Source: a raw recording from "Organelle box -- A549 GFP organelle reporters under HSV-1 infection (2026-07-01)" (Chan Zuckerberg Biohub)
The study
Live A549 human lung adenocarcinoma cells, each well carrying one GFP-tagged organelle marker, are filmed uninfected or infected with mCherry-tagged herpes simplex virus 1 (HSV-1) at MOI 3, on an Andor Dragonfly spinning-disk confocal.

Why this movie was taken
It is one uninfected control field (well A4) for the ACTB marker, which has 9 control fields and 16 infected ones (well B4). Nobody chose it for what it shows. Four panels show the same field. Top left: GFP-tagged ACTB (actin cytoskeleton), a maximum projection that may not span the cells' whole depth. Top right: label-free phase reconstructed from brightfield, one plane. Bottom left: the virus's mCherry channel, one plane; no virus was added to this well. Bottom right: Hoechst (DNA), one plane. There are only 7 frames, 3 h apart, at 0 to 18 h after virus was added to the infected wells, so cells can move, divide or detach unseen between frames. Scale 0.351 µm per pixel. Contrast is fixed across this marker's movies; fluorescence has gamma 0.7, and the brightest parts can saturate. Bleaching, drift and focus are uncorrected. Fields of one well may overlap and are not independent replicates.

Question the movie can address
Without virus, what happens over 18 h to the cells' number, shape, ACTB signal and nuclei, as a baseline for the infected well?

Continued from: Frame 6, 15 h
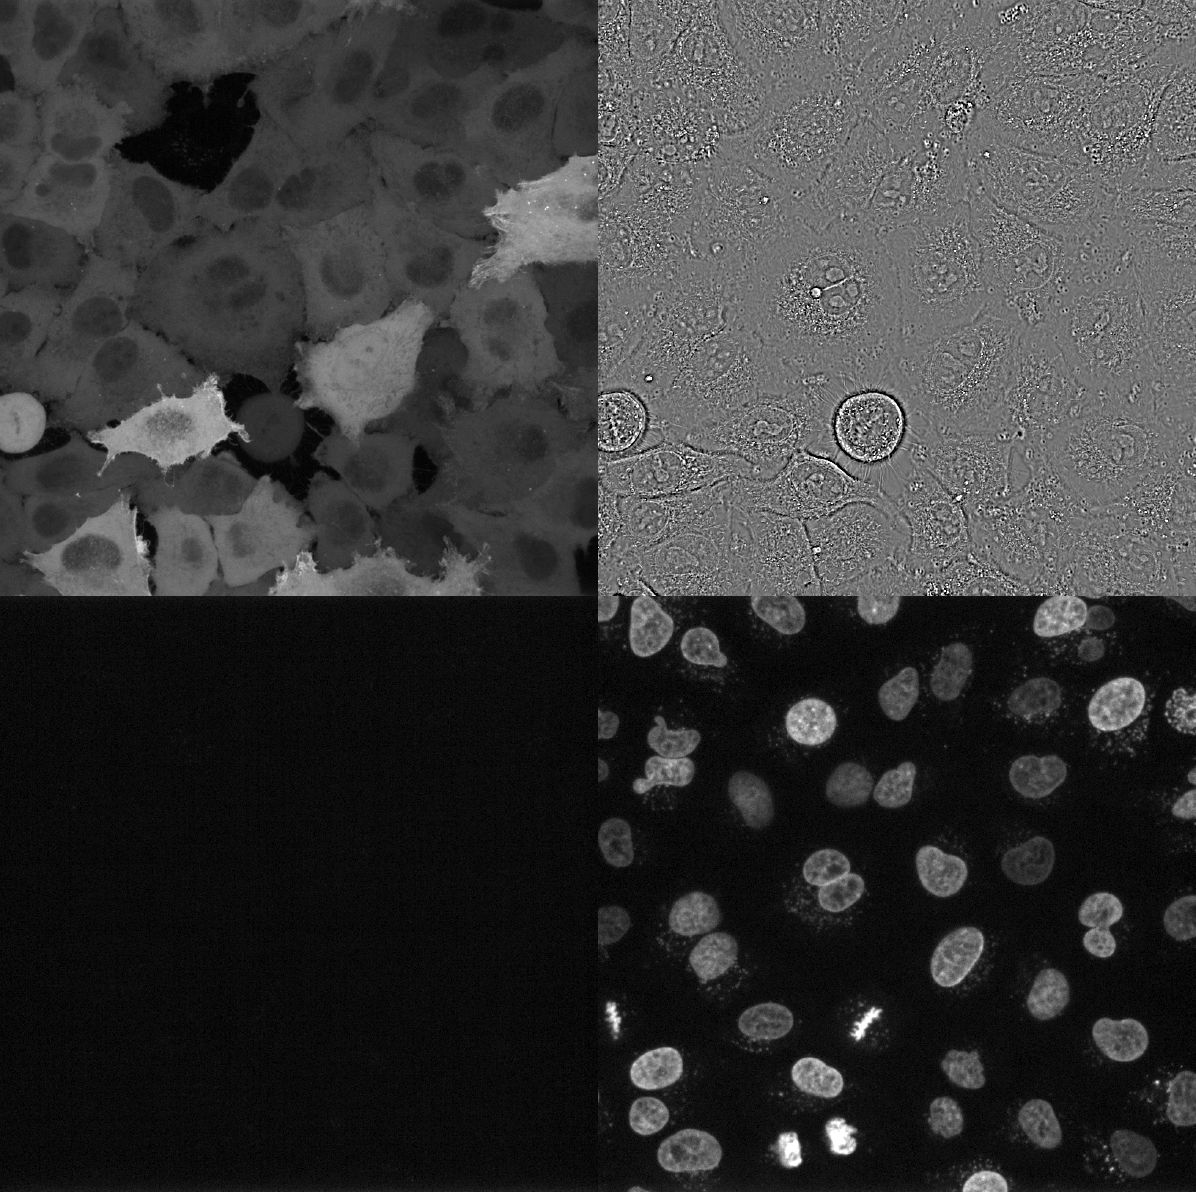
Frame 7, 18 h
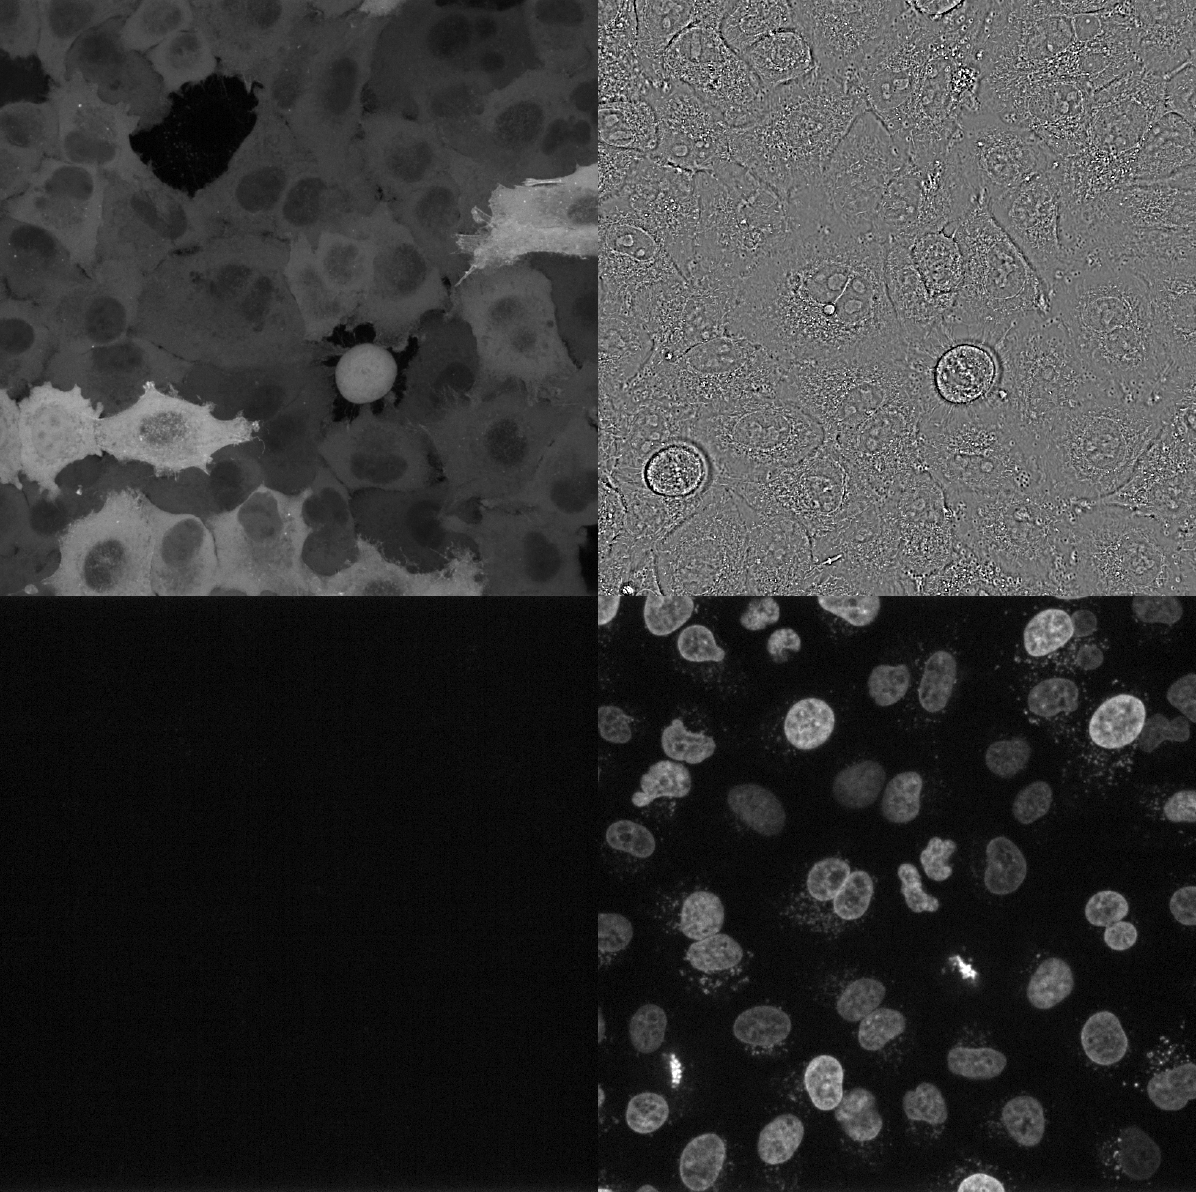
The uninfected cells are still dividing and successfully re-entering interphase. Both cells in metaphase at 15 h are gone: the dimmer one has left paired nuclei, its daughters have respread and the substrate around it is covered, while a spiky, flattened bright cell at the side margin is probably a daughter of the other. The two compact daughters near the lower edge have decondensed, one into an oval nucleus and the other into a lobed one, so decondensation has caught up with spreading. The condensing nucleus at the side margin has given way to two nuclei that exclude ACTB again, probably its daughters, one dim and lobed.

Three more large nuclei have become smaller pairs. Two of those pairs are lobed, probably because their envelopes have only recently re-formed. The broad bright cell beside the gap seen at 15 h has rounded into metaphase, re-exposing substrate laced with retraction fibres, and a dim cell lower down also shows a metaphase plate. The other large ACTB-dark patch is the cell with almost no GFP-ACTB, not a hole in the sheet.

Nuclei now number about 55, up from a little over 30, mostly through division plus some movement across the edges. The joined nuclei, the budded nucleus and the two micronucleus-like bodies at the upper margin persist, no clear death is visible in this interval, and mCherry remains empty. Rounding, brief gaps and odd nuclei therefore belong to the virus-free baseline.

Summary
Uninfected A549 cells maintain their sheet by crawling, spreading and dividing. Beta-actin probably cycles between soluble monomer and filaments, letting cells redeploy it as their margins change. GFP-ACTB stayed largely diffuse and dimmer over most nuclei, except in the brightest cell, with local enrichment at ruffles, spikes and some cell overlaps. From 0 to 6 h, cells spread and migrated into the open substrate, raising the ACTB-covered area from about 69% to 91%; nuclei stayed in the low to mid 30s with no clear mitotic figure. At 9 h, one cell had rounded in metaphase, a second was probably entering mitosis while flat, and another division had probably finished unseen. Divisions multiplied from 12 to 18 h. Rounded mitotic cells withdrew their margins, leaving retraction fibres and briefly reopening gaps, and GFP-ACTB filled them without the usual nuclear shadow. Daughters then respread, sometimes before their chromatin had decondensed. By 18 h about 55 nuclei were present, two further cells were in metaphase, and the sheet was closed except around the bright one; the other large ACTB-dark patch was a cell with almost no GFP-ACTB.

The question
This field answers partly. Number is clearest: nuclei rose from the low to mid 30s (0 to 6 h) to the high 40s at 12 h, about 50 at 15 h and 55 at 18 h, mostly by division, with some edge movement. Shape changed reversibly through spreading, elongation and mitotic rounding, which 9, 15 and 18 h show directly. ACTB relocated and varied strongly between cells; its median level within the covered area ended about 10% below the start, too little to separate from bleaching or focus, and the projection may be incomplete. Nuclei were mostly interphase, often notched, lobed or with micronucleus-like bodies from the start, with mitosis from 9 h. One probable dead cell or debris clump lay at the lower margin from 0 to 6 h and was gone by 9 h; no spread cell was seen dying, though 3 h gaps could hide detachment. One field cannot define the well's variability.

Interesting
1. Two sets of joined nuclei persisted from 0 to 18 h while neighbours divided. Each lies within one GFP-ACTB outline; the pair in the broad central cell is probably binucleate, while the other, sometimes pinched like a dumbbell, could be one lobed nucleus. Persistence is clear; arrest is uncertain. A FUCCI cell-cycle reporter, p21 staining and longer filming would test it.

2. Chromatin masses linked by a DNA strand at 12 h became nuclei with a tail and a bud at 15 h, still misshapen at 18 h. Missegregation may leave lasting nuclear defects without virus; in other work, chromatin bridges severed inappropriately lead to micronuclei (PMC8160109). I am moderately confident; minute-scale H2B imaging with lamin and centromere labels would test the link.

3. Mitoses clustered from 9 h. Three other control fields of this well also show few clear mitoses before 9 h, but one already has a metaphase at 0 h, so this is not a strict onset. Cells may have been partly synchronised by plating or medium change, or recovering from handling. Confidence is low, since these fields share one well. Counting mitoses per cell across separate wells, with EdU pulses and varied handling times, would distinguish these.

